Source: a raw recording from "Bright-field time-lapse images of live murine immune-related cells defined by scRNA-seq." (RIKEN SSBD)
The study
Single live mouse cells were filmed in bright field (Nikon Ti2-E), then isolated by an automated cell picker and typed by single-cell RNA sequencing. One set covers three cell lines (T cell, leukemia, hematopoietic progenitor); the other covers primary peripheral blood mononuclear cells (CD4+ T, CD8+ T and B cells).

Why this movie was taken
It is one of many recordings in a collection that pairs each cell's label-free movie with its sequencing-defined type; it was not chosen for a particular event. The central cell was typed as a primary B cell; any other cell in view is of unknown type. No treatment, stimulus or control is recorded; medium, temperature and substrate are unknown. Greyscale transmitted light, 20x objective, one focal plane: brightness is optical contrast that depends on focus, not a reporter. There are 30 frames, 1 min apart, 0 to 29 min. The field is 32 x 32 µm, enlarged 4x to 0.08 µm per pixel, with fixed contrast and no frames dropped or averaged. The crop appears re-centred on the cell in each frame (inferred), so travel across the dish cannot be read, and neighbours or debris may shift because the crop moves.

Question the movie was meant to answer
What do the cell's shape, outline, size and internal texture look like over 29 min, and do they change?

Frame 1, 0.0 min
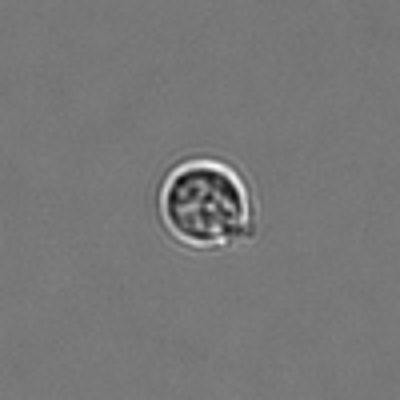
A single primary mouse B cell, identified by its later sequencing, sits alone with no neighbour in view. A resting B cell is mostly nucleus, wrapped in a thin shell of cytoplasm holding a few mitochondria and vesicles. Its actin cortex, tethered to the plasma membrane by ERM proteins and tensed by myosin II, keeps it round. In other work, chemokine, antigen or an adhesive surface can break that symmetry, giving a leading edge, a rear uropod or a spread contact. No stimulus is recorded here, so the movie asks how much shape and texture vary in a cell left largely to itself.

At the start the cell is compact and nearly spherical, about 7 µm across including its bright refractile rim, which fits a small, unactivated lymphocyte. The continuous, sharp rim over most of the circumference suggests an intact membrane, and there is no widespread blebbing. The mottled interior probably combines clumped chromatin with overlying organelles, which one unlabelled focal plane cannot separate.

The cell is not fully symmetric: on one flank a short dark projection of roughly 1–2 µm interrupts the rim. It may be a small protrusion or uropod-like tail, or attached debris; whether it changes shape or stays with the cell will help decide.

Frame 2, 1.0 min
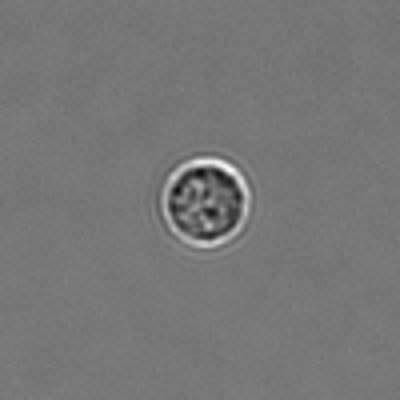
The B cell now has a closed, nearly circular outline: the short projection has gone within a minute and the rim runs unbroken where it had been interrupted. Cell diameter stays about 7 µm, so the loss brought no visible swelling or shrinkage, and the membrane appears intact.

If the projection was part of the cell, its actin probably disassembled while cortical tension drew the membrane back in; 1–2 µm in a minute is easily within reach of lymphocyte protrusions. That would make it transient, and weakens the idea of a stable uropod. Judged against the faint fixed background pattern, the body also moved about 1.5 µm away from the projection's side, as if a short tail had been drawn in behind it, although drift or a stage error could contribute. Loosely attached debris could equally have been left behind.

The internal mottling turned in the plane by about 20° and largely kept its pattern, so the cell, or its nucleus inside it, rotated without rolling over. A turn of that kind would leave the projection in profile on the rim, so its loss is probably real and not just a change of view.

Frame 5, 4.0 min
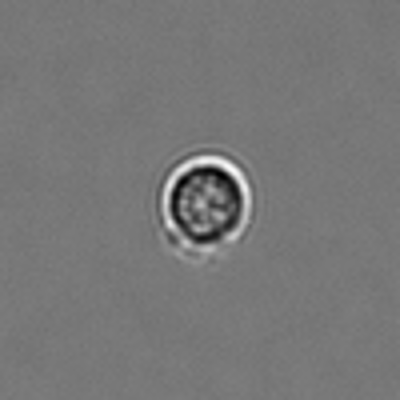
The B cell is breaking its round symmetry, probably by pushing out a thin, actin-driven ruffle or small lamellipodium from one side. The outline first shows a small notch, then that flank flattens slightly, and faint material appears just outside the neighbouring rim. By now it has become a low-contrast fringe with a thin outer edge, spanning about 5 µm of the circumference and reaching just over 1 µm beyond the body. Such weak contrast fits a sheet holding little but cytoplasm and actin. In other B cells, Arp2/3-branched actin builds such protrusions, which scan nearby surfaces (PMC8318000).

Gradual growth over about two minutes favours a protrusion made by the cell over debris. In the last minute the interior turned by only about 12°, so rolling explains the fringe poorly. The body also moved about 1.5 µm toward the fringe in that minute, judged against the fixed background pattern, which suggests that the ruffle gripped or led a small step. A cluster of small blebs remains possible.

The body is about 7.4 µm across. Its darker, smoother inner margin could reflect a slight rounding or lift, but focus could do the same.

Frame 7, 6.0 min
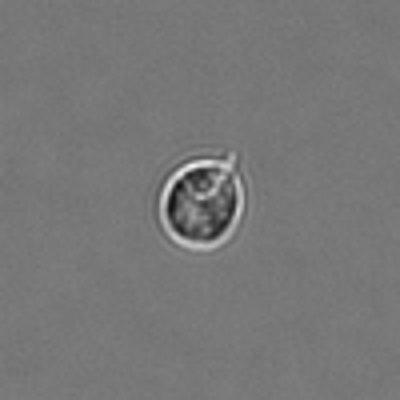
The B cell keeps remodelling its surface: it loses the fringe within a minute, then shows a new narrow projection on nearly the opposite side a minute later. At 5 min only a slight break in the rim marks the old site, so that protrusion did not develop into a stable leading edge. The body follows the change: against the fixed background it moved almost 1 µm further toward the fringe by 5 min, then reversed and moved about 1.5 µm toward the new projection by 6 min. The two protrusions therefore seem to have drawn the cell in opposite directions.

The new projection is about 1 µm long and joins a curved line that loops back across the cell body. This continuity suggests one membrane fold or ruffle lying above or below the body, with its end seen in profile where it crosses the edge. The loop could also be a vacuole or an indented nucleus, but neither would easily explain the link to the projection.

The cell may have retracted one ruffle and built another, which the reversal favours, or rolled and carried the same one round. The interior no longer matches its earlier pattern at any turn in the plane, so a roll is not excluded. The body is now slightly oval, about 6.6 by 7.5 µm, without swelling; its paler inner margin may reflect tilt or focus.

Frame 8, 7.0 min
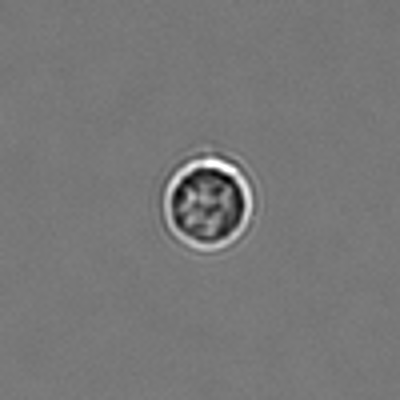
The B cell has rounded up again, and its projection and the looping line disappeared together within a minute. Their joint loss supports the idea that they were one surface fold, and makes a lasting vacuole or nuclear indentation less likely, although a turn of the cell or a focus change could hide either. The body moved back by a little over 1 µm, away from the projection's site, so the previous minute's step was nearly undone and this protrusion gave no lasting advance.

The rim is now closed and nearly circular, about 7 µm across. It is brightest on the flank where the projection stood, but that side has been brightest from the start, so most of this is optical. Only a slight extra thickness and some faint material just outside the rim, within about 2 µm of the old site, hint at the last of the fold, probably being drawn in by cortical tension as its actin disassembled.

Without the loop, the interior shows coarse dark and pale patches, which fit clumped chromatin with overlying organelles. So far every protrusion has been short-lived, with no sign of sustained polarity.

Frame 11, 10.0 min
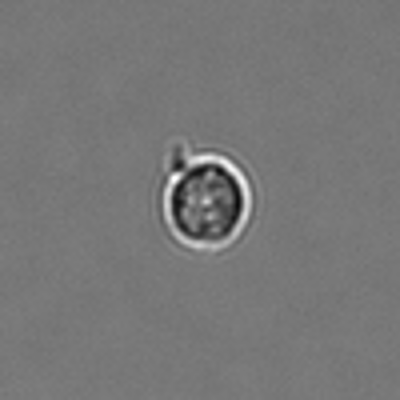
The B cell stays round for a minute, flattens one flank at 9 min, and by 10 min shows its longest projection so far on nearly the opposite side. This finger is about 2 µm long and 1 µm wide, with a dark base next to a bright spot on the rim and a fainter tip. The cell could have built it in under a minute, since actin polymerization can extend a membrane at a few µm per minute. A myosin-driven squeeze could instead have pushed out a bleb, although the narrow shape fits a small ruffle or uropod-like tail better. The body stays within about 0.6 µm of its place each minute, so the finger has not drawn the cell along.

The interior did not simply change at first: from 7 to 8 min its pattern turned in the plane by about 40° while staying recognisable, carrying one dark patch with it, and it may have turned back by 9 min. The cell, or the nucleus inside it, can therefore spin without rolling over. By 10 min the pattern no longer matches clearly, so a roll that brought the finger into profile remains possible. Debris reattaching is less likely but not excluded. The body shows no obvious swelling, and the changing sites still give no evidence of a lasting front.

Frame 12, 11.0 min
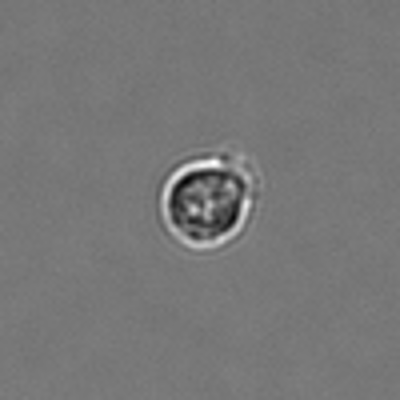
The B cell now carries a broad, thin membrane sheet in place of the finger, about a quarter of the way round its circumference. The sheet spans roughly 5 µm of the edge and reaches about 1 µm out, with a dark spot at one end. The usual bright rim is dimmed beneath it, and the body bulges into a blunt shoulder there, making the outline less oval and more angular.

This resembles the fringe at 4 min and suggests that finger and fringe could be two views of one kind of structure: an actin-supported ruffle looks narrow and dark edge-on, but broad and faint face-on. The "finger" at 10 min may therefore not have been truly finger-shaped. The cell could have turned, consistent with its rearranged interior, or retracted one ruffle and extended another; one-minute sampling cannot separate these. Simple attached debris fits less well. Unlike at 4 min, the body hardly moved, by under 0.5 µm, so a sheet this broad does not always bring a step. The body remains about 7 µm across, without obvious swelling.

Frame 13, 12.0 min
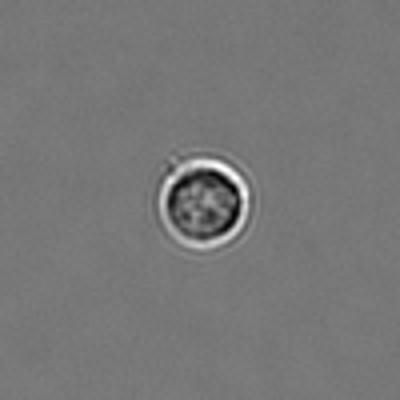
The B cell has pulled in most of its membrane sheet and rounded up, as it did at 7 min. The broad fringe and blunt shoulder are gone, leaving a nearly circular outline about 7 µm across with an almost continuous rim. Cortical actomyosin tension probably drew the body round as the sheet's actin disassembled. The body moved less than about 0.5 µm, so the sheet was withdrawn without carrying the cell anywhere.

A small projection, roughly 1 µm long, now stands about a quarter-turn from the sheet's centre, close to where the finger stood at 10 min. Its dark base and faint tip recall that finger and the dark spot at the sheet's end. One persistent ruffle, turned edge-on by rolling, could therefore explain all three, and the rearranged interior agrees, though a second ruffle at a favoured site would look the same. Rolling alone need not remove the shoulder, so some real retraction is likely too. The body shows no obvious swelling or lasting polarity.

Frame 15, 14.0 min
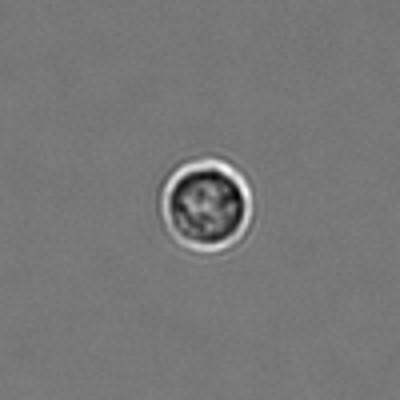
The B cell loses its last clear projection, returning to a nearly smooth outline with one blunt corner. At 13 min the 1 µm projection is replaced by a narrow break in the rim with faint material outside, about an eighth of a turn further round. By 14 min the rim has closed and only a slight peak remains close to that site, so the membrane was probably drawn in there as its actin disassembled.

The interior helps to separate turning from new growth. By 13 min its pattern had turned in the plane by only about 16°, roughly a third of the projection's shift, and was otherwise largely kept. A simple turn of the whole cell therefore does not account for the move; one ruffle probably retracted as another formed, or the ruffle slid along the surface. A bright central spot appears at 13 min and is gone a minute later, which could be focus or organelle movement.

The body stays within about 0.5 µm of its place. It is about 7.2 by 7.5 µm, without obvious swelling.

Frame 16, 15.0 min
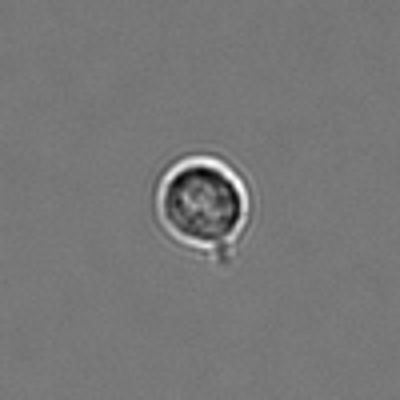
The B cell has pushed out a new projection within a minute, nearly opposite the blunt corner seen at 14 min, which has now smoothed away. The projection is about 1.5 µm long and 1 µm wide, with a dark core, pale sides and faint material along the neighbouring rim, so it may be a ruffle seen partly edge-on. The body's flanks straighten and converge toward it, suggesting that cortex and membrane deform together at its base; attached debris would explain that less well.

This time much of the interior pattern persists: the dark patches near two flanks and the one below the pale centre keep roughly the same places. A large roll is therefore unlikely over this minute, which favours local actin assembly, though a small tilt could still have exposed a fold hidden above or below the body. Earlier turns remain possible. The body stays about 7.4 µm across without obvious swelling, and whether this site lasts will test for polarity.

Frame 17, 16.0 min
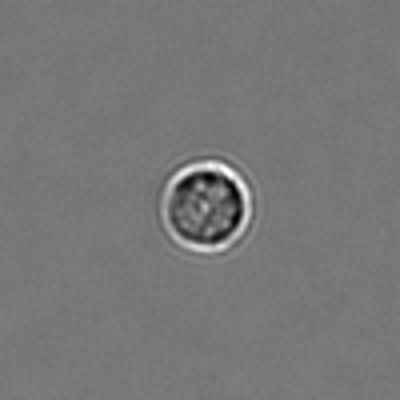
The B cell has lost its latest projection within a minute and rounded up again, to about 7.3 µm across, so this site fails the polarity test set at 15 min. The rim is closed where the projection stood. A slightly flattened flank beside that site may be a remnant of the cortex that converged on its base, which would fit membrane being drawn back in place as actin disassembled and cortical tension recovered.

The interior does not hold steady this time. The dark patches seen at 15 min are largely replaced by a bright spot near the centre, another near the far edge, and a dark band running from the centre toward the rim. That band could be the ruffle, now carried over or under the body by a turn, but chromatin clefts, organelle movement or a focus change could produce it too. Retraction and rolling therefore both remain possible, without obvious swelling or shrinkage.

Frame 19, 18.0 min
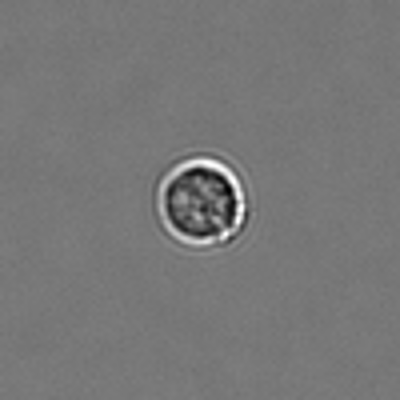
The B cell spends a minute with a smooth, closed rim, slightly elongated to about 7.1 by 7.7 µm, then by 18 min shows another membrane disturbance. A thin dark crescent lies just outside roughly 3 µm of its edge, reaching only about 0.5 µm out, and one end meets a bright spot and a narrow break in the rim. This is probably a low, actin-supported ruffle, either starting to grow or folding back; a loose bleb is less likely, since the crescent hugs the cortex.

A pale streak runs inward from the break, recalling the fold that crossed the body at 6 min, so part of this ruffle may lie above or below the cell. The interior has rearranged again, so a turn could have brought it into profile. Yet this flank already looked slightly flattened at 16 min, which leaves room for renewed local cortical activity. The opposite flank has flattened slightly too, while the body, about 7 µm across, shows no swelling.

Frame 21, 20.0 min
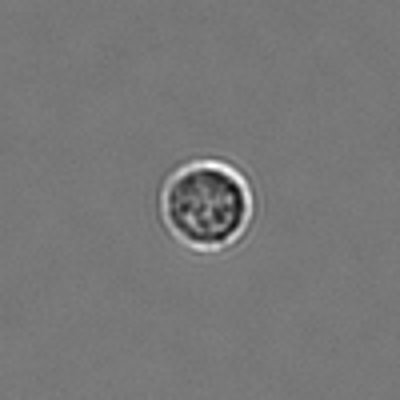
The B cell builds the low crescent into a wider ruffle, then loses it within the next minute as the whole cell steps toward it. At 19 min the disturbance occupies the same flank as before, but its faint fringe runs along roughly 5–6 µm of the edge and reaches about 1 µm out. This shows that the crescent at 18 min was growing rather than folding back. The rim behind it breaks into bright beads with a dark patch at one end, probably a thin actin-supported sheet with several folds, although a row of small blebs could look similar.

By 20 min the sheet is gone and the cell is nearly circular, about 7.3 µm across. Against the fixed background its body has moved about 2.5 µm in the ruffle's direction, its largest step so far, as if the sheet had gripped and the cortex then drew the cell up to it. Over the same minute the interior turned as a unit by about 24° and kept its pattern. A slight nick on the rim sits just where that turn would carry the dark patch, so it is probably the last of the fold, and the whole cell probably turned, not only its nucleus. An in-plane turn cannot hide the rest of the sheet, so it was truly drawn in.

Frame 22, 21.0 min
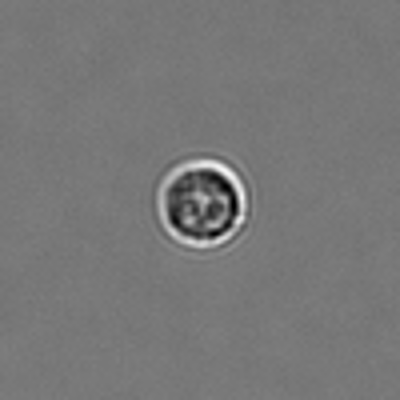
The B cell stays rounded after drawing in its ruffle, and its remaining surface activity is down to one small irregularity. The nick seen at 20 min has nearly closed, while a bright bead less than 1 µm across, with a slight notch beside it, has appeared about an eighth to a sixth of a turn away. It could be a ruffle starting, the last of one folding back, or a tiny bleb; a granule on the surface is also possible.

Rolling explains this shift poorly: three pale internal patches and the dark one between two of them keep nearly the same places, so the cell did not turn by that much in the plane. Separate local changes in cortical actin and membrane are more likely, though a slight tilt remains possible. The dark patch on the other side does change, which may reflect organelle movement or focus. The body remains just over 7 µm across, with no sustained polarity.

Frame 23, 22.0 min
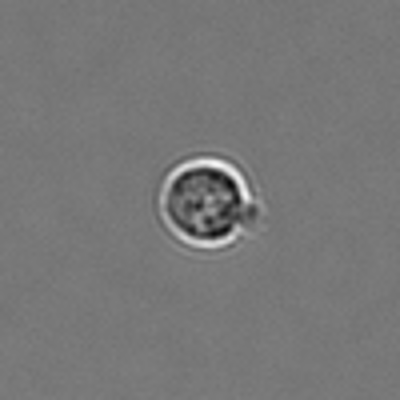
The B cell has turned the small bead seen at 21 min into a clear projection within a minute. It stands at almost the same place on the edge, so the bead was probably a protrusion starting rather than the last ruffle folding back. The projection reaches about 1.5 µm out through a gap of roughly 2 µm in the rim, with a dark core and a fainter, wider fringe. That fits a folded, actin-supported ruffle seen partly edge-on; a small cluster of blebs is less likely but possible.

Two internal dark patches, near the centre and below it, keep roughly their places, which favours local outgrowth over a large roll, though a tilt could still have brought a fold into profile. A third dark patch now lies closer to the projection's base and almost joins it, perhaps cytoplasm or organelles drawn that way, or the fold continuing over or under the body. The body stays about 7.2 µm across, so the cell has not visibly swollen.

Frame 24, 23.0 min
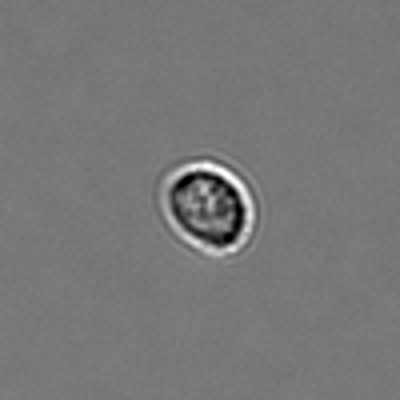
The B cell now deforms and moves as a whole: its projection disappears within a minute while the body becomes a blunt, tapered oval of about 6.7 by 8.2 µm, its most elongated shape so far. Against the fixed background the body has moved about 2 µm, closely in the direction in which the projection pointed. A protrusion that grips and then pulls or is filled by the body would produce both changes, so this looks like one small crawling step. Its projected area stays within the earlier range, so contents were redistributed without swelling. Uneven myosin II tension in the cortex, stronger around the flanks, could narrow the body and push cytoplasm toward the ends. A turn could also expose a long axis previously hidden in depth, but would not by itself move the cell.

The tapered end lies about an eighth of a turn from the lost projection, with a dark patch inside it and a slightly beaded rim. The ruffle may have folded back into this end, although a roll could have carried it there. The interior has rearranged and its dark margin is thicker, which fits a turn or shape change, but also focus. This could be an early polarized shape, but only persistence would support that.

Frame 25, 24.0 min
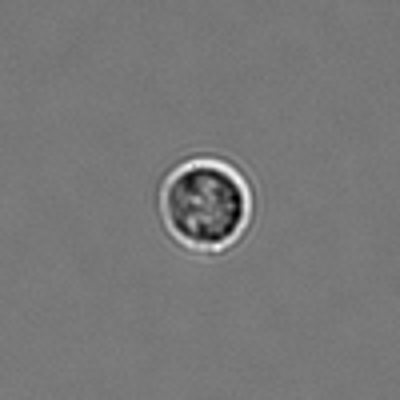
The B cell rounds up within a minute, so the tapered oval at 23 min was not the start of lasting polarity. The body is now nearly circular, about 7.4 µm across, with almost the same projected area as the oval, so contents have been redistributed without visible swelling. Cortical myosin II tension has probably evened out around the cell, letting cytoplasm and perhaps the nucleus relax back from the ends. A simple elongated body rolled end-on should look like a smaller circle, nearer 6.5 µm, so real rounding fits better, although a body with three unequal axes could still give this view by turning.

A bright bead with a slight notch remains on the rim close to the former tapered end, with dark material just inside, perhaps the last of the folded ruffle or a new one starting. The rest of the interior has rearranged and its dark margin has thinned on one side, so some turning or focus change may accompany the rounding.

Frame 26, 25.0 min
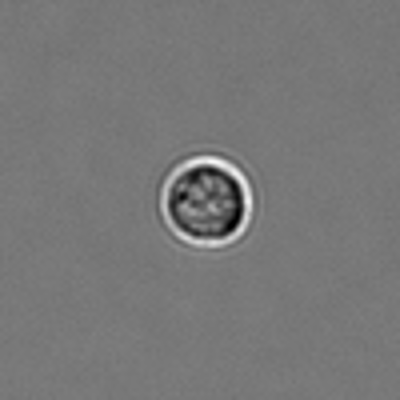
The B cell finishes smoothing its surface: the bead and notch left near the former tapered end are gone, and the rim is closed and nearly circular. The bead was therefore more likely the last of a fold than a new ruffle starting, unlike the bead at 21 min, which grew. Its remaining actin probably disassembled as cortical tension drew the membrane flush, leaving only a slightly flattened edge there. The body moved about 1.2 µm, broadly toward that side, so a little forward movement may have accompanied the smoothing. The cell is still about 7.4 µm across, so rounding has held for a minute without visible swelling.

Inside, a compact dark spot under 1 µm wide has appeared near the flank, about a third of a turn from the lost bead. It could be an organelle or chromatin clump entering focus, or a ruffle seen end-on. Much of the central texture has changed, but a dark patch near the rim beyond this spot keeps roughly its place, which argues against a large in-plane turn, though not a tilt.

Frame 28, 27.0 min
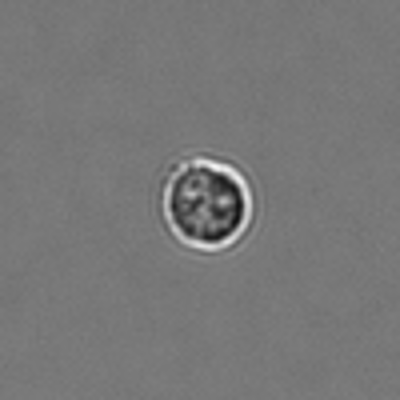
The B cell raises a new ruffle from its smooth surface within a minute, then begins to fold it back as the body moves up to it and deforms. At 26 min the rim breaks into beads along about 3 µm, and a faint fringe reaches roughly 1 µm beyond, probably a thin actin-supported sheet as at 19 min, though small blebs could look alike. By 27 min the broad fringe has gone, leaving a dark nub and a narrow gap in the rim on the same flank. Against the fixed background the body has moved about 2 µm toward that flank, which largely reverses the direction of its steps at 20 and 23 min. Beside the gap, the body forms a blunt shoulder and the neighbouring edge flattens, suggesting uneven cortical tension at the ruffle's base.

The dark internal spot from 25 min stays near its place as a broader patch at 26 min, so it was probably an organelle or chromatin clump and not this ruffle seen end-on. Local outgrowth is favoured for that minute. By 27 min that patch has faded, but a bright spot near the far flank and a dark patch near the centre keep roughly their places, so a large turn is unlikely then too. The body, about 7.1 by 7.5 µm, shows no swelling.

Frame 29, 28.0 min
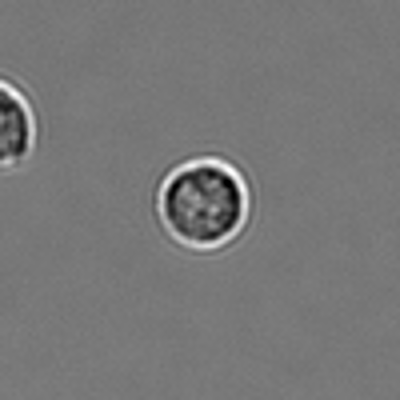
The B cell draws in its ruffle and rounds up within a minute. The dark nub, gap and blunt shoulder are gone, leaving a closed rim about 7.4 µm across, within its earlier range and without clear swelling. As before, the ruffle's actin probably disassembled while cortical tension evened out the body, which moved less than 1 µm. A dark streak now runs inward from the rim close to the ruffle's former site. It could be the fold lying above or below the cell, as at 6 min, or a chromatin cleft. The rest of the interior has rearranged, so turning or focus change may contribute.

A second cell of unknown type now lies partly in view, separated by about 11 µm of clear medium, so the two are not in contact. Because the B cell hardly moved against the fixed background, the neighbour must have come in by roughly 2–3 µm or more. It could have drifted or crawled, and the B cell's round shape gives no sign of directed migration toward it.

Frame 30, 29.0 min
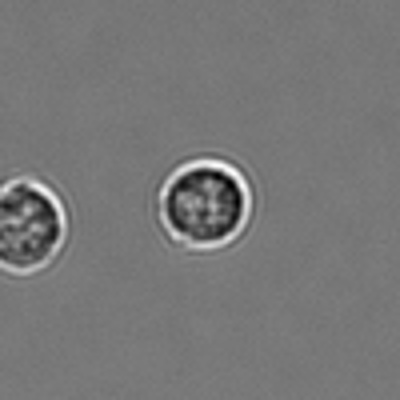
The B cell is disturbing its smooth surface again: within a minute a small bead and notch, about 1 µm across, break its rim roughly a third of a turn from the dark streak seen at 28 min. This may be a ruffle starting or a small bleb, and the recording ends before it can resolve. The interior has turned in the plane by about 16° but largely kept its pattern, while the streak has faded. This argues against a roll and favours a transient fold over a fixed chromatin cleft.

The neighbour, also round and slightly larger at nearly 8 µm across, has shifted about 8 µm relative to the B cell, narrowing the gap to 7–8 µm. The B cell itself moved only about 0.6 µm, so nearly all of this is the neighbour's travel. Naive mouse B cells average about 8 µm/min inside lymph-node follicles (PMC9627044), so crawling is possible. The neighbour does not look polarized, and passive drift or rolling is as likely, though a flow that moved it would have to leave the B cell in place.

Across the sampled 29 min, the B cell repeatedly forms short-lived protrusions and rounds up at about 7 µm. It takes a few 1–2.5 µm steps and ends about 5 µm from its start, without clear swelling or lasting polarity.

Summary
A small B lymphocyte stays round because tension in its actomyosin cortex balances internal pressure, while local actin assembly can push thin membrane folds outward. That machinery is inferred from other work; a mouse B-lymphoma line forms ruffles constitutively without antigen (PMC11502673). The movie shows only shape, optical texture and position. The cell alternated between a smooth, round state (1, 7, 16, 20, 25 and 28 min) and brief protrusions. These looked like narrow projections at 0, 6, 10, 15 and 22 min and like broad, faint fringes at 4, 11, 19 and 26 min, probably ruffles seen edge-on or face-on. Most were gone or changed within a minute or two. At 19 min a low crescent widened into a sheet, and at 22 min a small bead grew into a projection, so some were built locally. Several came with a step of the whole body in their direction: about 1.5 µm at 4 and 6 min, 2.5 µm at 20 min and 2 µm at 23 and 27 min. Between 7 and 18 min the cell stayed almost in place despite its protrusions. At 23 min the body also became a tapered oval, then rounded by 24 min. The interior sometimes turned in the plane by 10–40° while keeping its pattern. A second cell of unknown type came into view at 28–29 min without touching it.

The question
The movie answers this partly. Outline and shape are clear: the cell is a nearly round body with a bright rim, about 7–7.5 µm across, which repeatedly forms and loses protrusions of 1–2 µm. Compare 0 and 10 min with 16 and 29 min. Its greatest elongation, 6.7 by 8.2 µm, is at 23 min. Projected size shows no clear trend, so there is no visible growth or swelling, though volume was not measured. The texture stays mottled. Its pattern is kept, still or turned, in several intervals (0–1, 3–4, 7–8, 12–13, 14–15, 19–21 and 28–29 min) and is largely replaced in many others, where rolling, organelle movement and focus cannot be told apart. One-minute sampling misses how most protrusions start and end. Another B cell of the collection is as round (median axis ratio 1.06 in both) and shows brief notches too, whereas a CD8+ T cell from the same plate is often elongated (median 1.5). This fits B cells being rounder here, but so few cells cannot establish it.

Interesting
1. The cell's larger steps line up with its protrusions, mostly toward them, more closely than chance predicts, yet it kept no lasting front and ended only about 5 µm away. Brief grip by ruffles without a cue to stabilise polarity would explain this. I am fairly sure of the link but not of adhesion, since the background pattern used as reference could belong to the optics, which would add stage error. Imaging F-actin and surface contacts every few seconds beside fixed beads, with and without an Arp2/3 inhibitor, chemokine or an adhesive ligand, would test it.

2. The body elongated at 23 min as it moved about 2 µm the way its projection had pointed, and rounded by 24 min with similar projected area. This could be one crawling stroke, or a brief, uneven contraction of the cortex. I am moderately sure the shape changed, since simple rolling should have given a smaller circle. Fast 3D imaging of myosin II, with and without blebbistatin, would test the cause.

3. The interior turned as a unit by about 20° at 1 min, 40° at 8 min and 24° at 20 min. At 20 min a nick on the rim lies where the same turn would carry the ruffle's dark patch, so the whole cell probably turned; in the other cases the nucleus may have rotated inside it. At 13 min the projection shifted three times further than the interior, so not every shift is a turn. Tracking labelled chromatin together with surface-bound beads in 3D would separate them.

